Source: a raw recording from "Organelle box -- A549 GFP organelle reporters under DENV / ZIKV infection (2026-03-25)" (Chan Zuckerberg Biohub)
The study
Live A549 human lung adenocarcinoma cells, each well carrying one GFP-tagged organelle marker (NPM1, H2BC21, ACTB, SLC3A2 or G3BP1), were imaged every 6 h on a spinning-disk confocal in two uninfected wells, a Dengue-virus well and a Zika-virus well. The collection allows organelles to be compared across these conditions.

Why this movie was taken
It is one of 9 G3BP1 fields from the Zika well, D5; fields of one well may overlap and are not independent replicates. It was not chosen for what it shows and may be uneventful. Left: GFP-tagged G3BP1, a marker for stress granules, as a maximum projection that may not span the whole cell depth (gamma 0.7; the brightest parts can saturate). Right: label-free phase reconstructed from brightfield, one plane. No channel reports which cells are infected. There are 4 frames, at 0, 6, 12 and 18 h after the first; filming began a few hours after virus was added, dose not given. Scale 0.353 µm per pixel. Cells can move, divide or detach unseen between frames. Bleaching, drift and focus are uncorrected.

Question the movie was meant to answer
In a well given Zika virus, do the distribution of G3BP1 and the appearance of the cells change over 18 h, and if so, when and in which cells?

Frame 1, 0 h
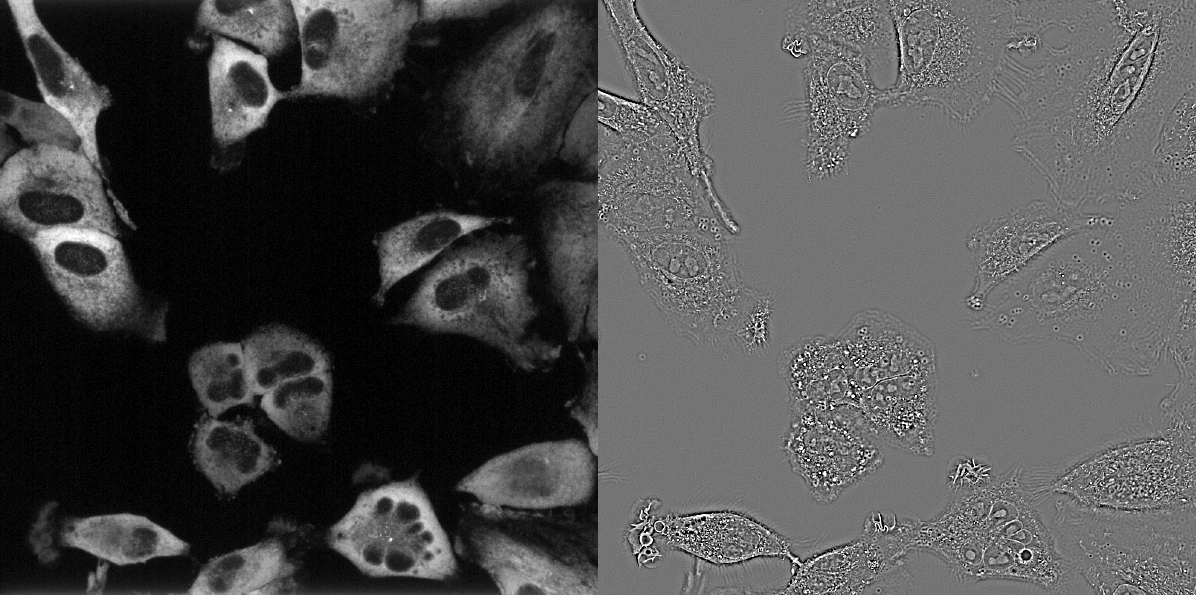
The A549 cells are holding G3BP1 in its resting state: GFP-tagged protein fills the cytoplasm diffusely and is largely excluded from the nuclei, with no cell packed with bright granules. G3BP1 is an RNA-binding protein. When stress stalls translation, for example when PKR senses double-stranded RNA and phosphorylates eIF2α, released mRNAs let it condense with them into stress granules. Zika virus replicates on remodelled ER membranes beside the nucleus; in other work it often suppresses granule assembly and recruits G3BP1 to viral RNA, so infection need not produce granules. The experiment asks whether this pool redistributes or the cells deteriorate.

A few hours after virus addition, most cells are spread and attached, some to neighbours. A few carry faint puncta near the nucleus, too small and sparse to call a stress response. Expression differs between cells, and thickness also affects brightness in the projection.

Two groups already stand out. A compact cluster of four has lobed or indented nuclei and coarsely granular cytoplasm in phase. A lower cell contains several rounded G3BP1-poor compartments, with matching outlines in phase: probably multiple or fragmented nuclei, perhaps after failed mitosis, though vacuoles could contribute. Perinuclear viral membranes can indent nuclei, but these shapes also occur in uninfected cancer cells, so neither group can be called infected.

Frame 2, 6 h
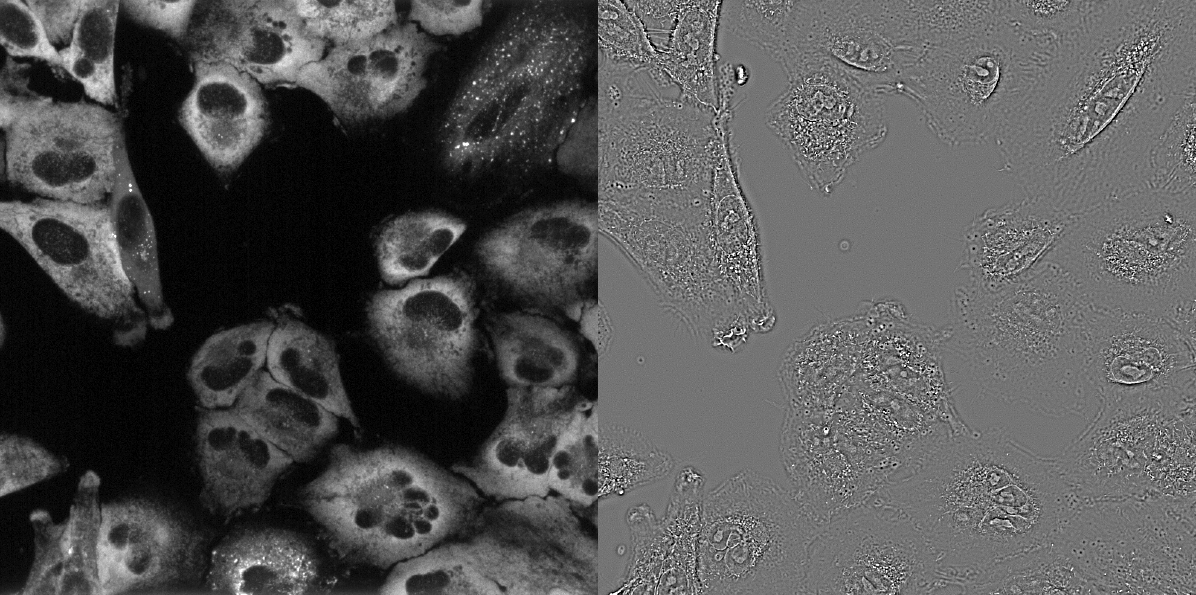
A minority of cells have now condensed G3BP1 into bright foci, while their neighbours keep the protein diffuse. The clearest is the large, thin cell at the upper right: its cytoplasm was smooth at 0 h and is now filled with well over a hundred small, separate puncta, yet it stays flat and attached, with its elongated nucleus little changed. A second cell, cut off by the lower edge, is crowded with foci around its nucleus, and a slender cell on the left holds a few larger ones; neither can be traced back with confidence.

Such a patchy response suggests individual cells sensing viral RNA rather than a stress felt across the well, and in uninfected wells of the same experiment no cell fills with foci like this. The foci may be stress granules, made when PKR stalls translation. But in A549 cells double-stranded RNA often activates RNase L instead, and the resulting RNA decay yields smaller, rounder G3BP1 bodies without PKR (PMC7008361); G3BP1 alone cannot separate the two. Diffuse cells may still be infected.

The cell with many rounded compartments has kept them while spreading flatter, and the four-cell cluster has also spread, so neither is visibly deteriorating. Lobed nuclei also occur in several granule-free cells, so nuclear shape does not predict this response.

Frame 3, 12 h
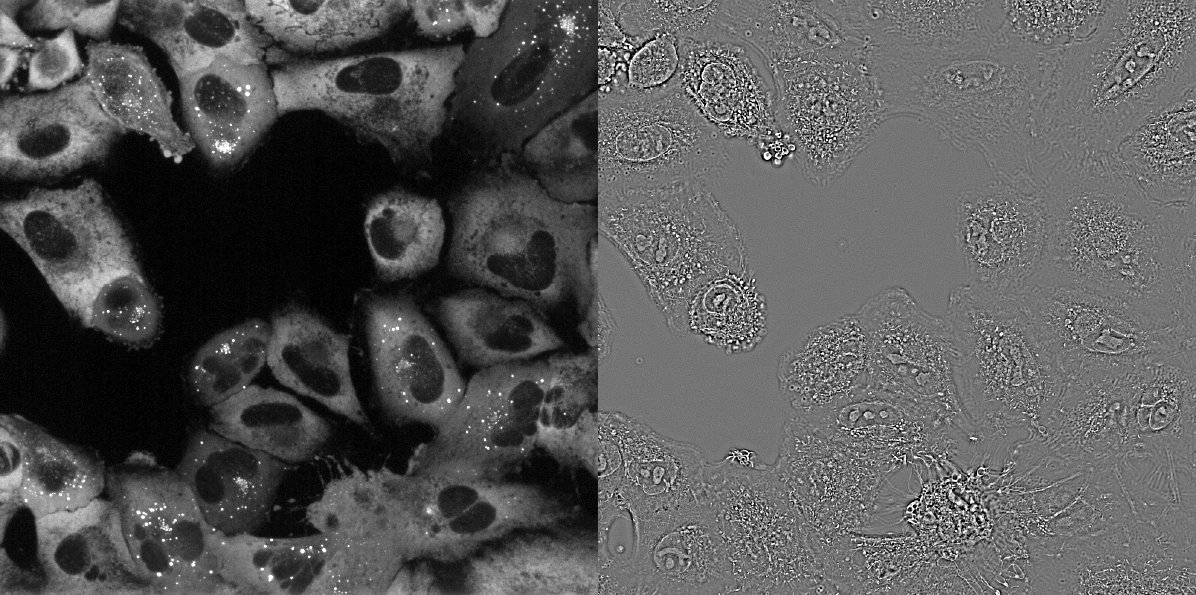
G3BP1 condensation has spread from a few cells to roughly a third of those in view, so the response is recruiting new cells over hours rather than fading. The cell right of the four-cell cluster and its lobed-nucleus neighbour, both essentially diffuse at 6 h, now hold bright foci, as do two of the four cluster cells. Their immediate neighbours stay diffuse. Uninfected wells show only one or two specks per cell at this time, so culture stress alone is an unlikely cause; the staggered onset fits infection advancing at different rates, through PKR or RNase L.

Several responders also gather fine foci beside the nucleus, perhaps near the microtubule-organising centre. The upper-right cell now has fewer, brighter foci, many gathered beyond one end of its nucleus, suggesting fusion, transport or disassembly and reassembly.

A second pattern begins without granules: in the lobed-nucleus cell at the far right, G3BP1 forms a smooth zone about one and a half times as bright as the surrounding cytoplasm, fitted into the nuclear notch.

Most responders remain spread. Where the cell with many rounded compartments lay, a cell has contracted into a dense, rough body trailing retraction fibres, with few foci. It may be the same cell deteriorating, but a spread, granular cell beside it also has a divided nucleus, so the match is open and granules do not clearly predict this retraction.

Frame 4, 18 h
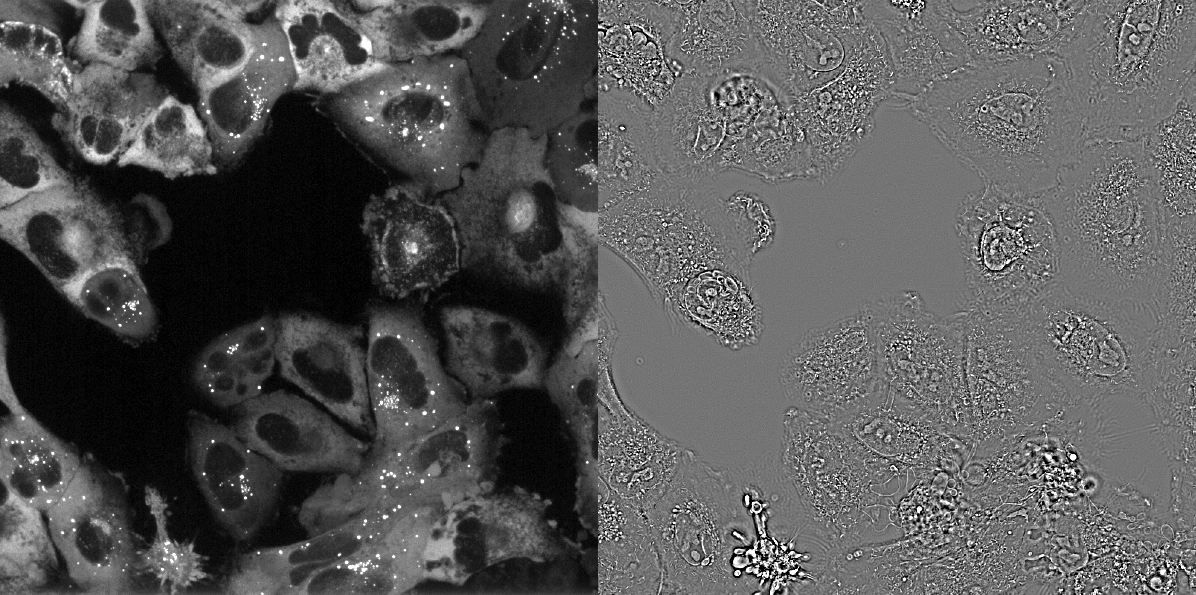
G3BP1 now redistributes in two ways. Granules persist: the two granular cells of the four-cell cluster keep their foci while the other two stay diffuse, so this is a sustained difference between neighbours. The broad upper cell with the oval nucleus, diffuse at 12 h, appears to be a new responder, its nucleus now ringed by large foci. Nearly half the cells in view now hold foci, against none with comparable clusters in uninfected wells.

Elsewhere G3BP1 concentrates in a smooth, bright zone beside the nucleus. In the left cell this is new, and its oval nucleus has become indented around a zone nearly three times as bright as the cytoplasm; in the lobed-nucleus cell at right the zone has intensified to about four times. In other work Zika replication vesicles cluster on one side of the nucleus in A549 cells, within an aggresome-like body at the microtubule-organising centre (PMC13288479). These cells may therefore be infected with little granule assembly, though G3BP1 was not enriched at Zika replication organelles in A549 cells (PMC10830107), so an aggresome, crowded organelles or thickness could explain the signal.

The small round cell at right, granule-free at 12 h, has lost most of its diffuse cytoplasmic G3BP1, leaving a bright centre and a ragged rim, probably through a failing membrane. A shrivelled, spiky cell near the lower edge holds foci, and other cells at the lower right and upper left look rough or blebbed. Damage therefore appears in cells with and without visible granules; infection of these individual cells is unproven.

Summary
G3BP1 is an RNA-binding protein that stays diffuse in the cytoplasm until stalled translation releases mRNAs, with which it condenses into stress granules. Viral double-stranded RNA can trigger this through PKR; in A549 cells it often activates RNase L instead, giving smaller G3BP1 bodies (PMC7008361). Zika can also suppress granules: in one study only about 10% of infected A549 cells held them at 24 h (PMC10830107).

At 0 h the A549 cells held mostly diffuse G3BP1, with a few faint puncta. By 6 h a minority had many foci, most clearly the thin upper-right cell, which had been smooth. By 12 h roughly a third of the cells in view contained foci, including two of the four cluster cells; one cell began a smooth juxtanuclear zone, and one lower cell had contracted into a dense body. At 18 h the two granular cluster cells kept their foci, a broad upper cell had joined them, and nearly half the cells held foci. Two other cells concentrated G3BP1 smoothly beside indented nuclei. A small round cell lost most of its diffuse G3BP1, and a shrivelled, spiky cell lay near the lower edge. Most cells remained attached and spread.

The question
The movie answers it largely for the well, not for single cells. G3BP1 distribution clearly changes: foci are rare and faint at 0 h, prominent in a minority at 6 h, in about a third at 12 h, and in nearly half at 18 h. The upper-right cell shows onset between 0 and 6 h, two cluster cells between 6 and 12 h, and the broad upper cell between 12 and 18 h, while neighbours stay diffuse. Smooth juxtanuclear accumulation begins in one cell by 12 h and is strong in two at 18 h. Cell appearance worsens in a few cells at 12 and 18 h, with or without visible granules. Four fields from the two uninfected wells keep G3BP1 diffuse, with one or two specks per cell, throughout; a second field of the Zika well repeats the change. The granules therefore go with virus exposure, but this is a single Zika well and infection is unmarked, so which cells are infected remains unanswered.

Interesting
1. In the left and right cells a G3BP1-rich zone, roughly three to four times the cytoplasm at 18 h, sits in a nuclear indentation; it appears after 12 h in one and strengthens from 12 h in the other. It could mark the aggresome-like site where Zika replication vesicles cluster in A549 cells (PMC13288479). The zone is clear, its identity is not: lobed nuclei are common in uninfected cells, and G3BP1 was not enriched at Zika replication organelles elsewhere (PMC10830107). Staining for dsRNA, NS3, vimentin and Golgi would test it.

2. Touching cluster cells keep opposite G3BP1 states from 12 to 18 h. They may differ in infection stage, PKR or RNase L activity, or G3BP1 level. The difference is fairly certain at these two times, but granules could cycle unseen. Imaging every few minutes, then staining for phospho-eIF2α and viral RNA, would distinguish these.

3. The upper-right cell's foci become fewer and brighter between 6 and 12 h and gather near one end of the nucleus. Fusion, transport or reassembly is plausible, with moderate confidence given the projection and that part of the cell lies outside the view. Fast imaging would follow them, and loss of PKR or of RNase L would show whether they are stress granules or RNase L bodies.

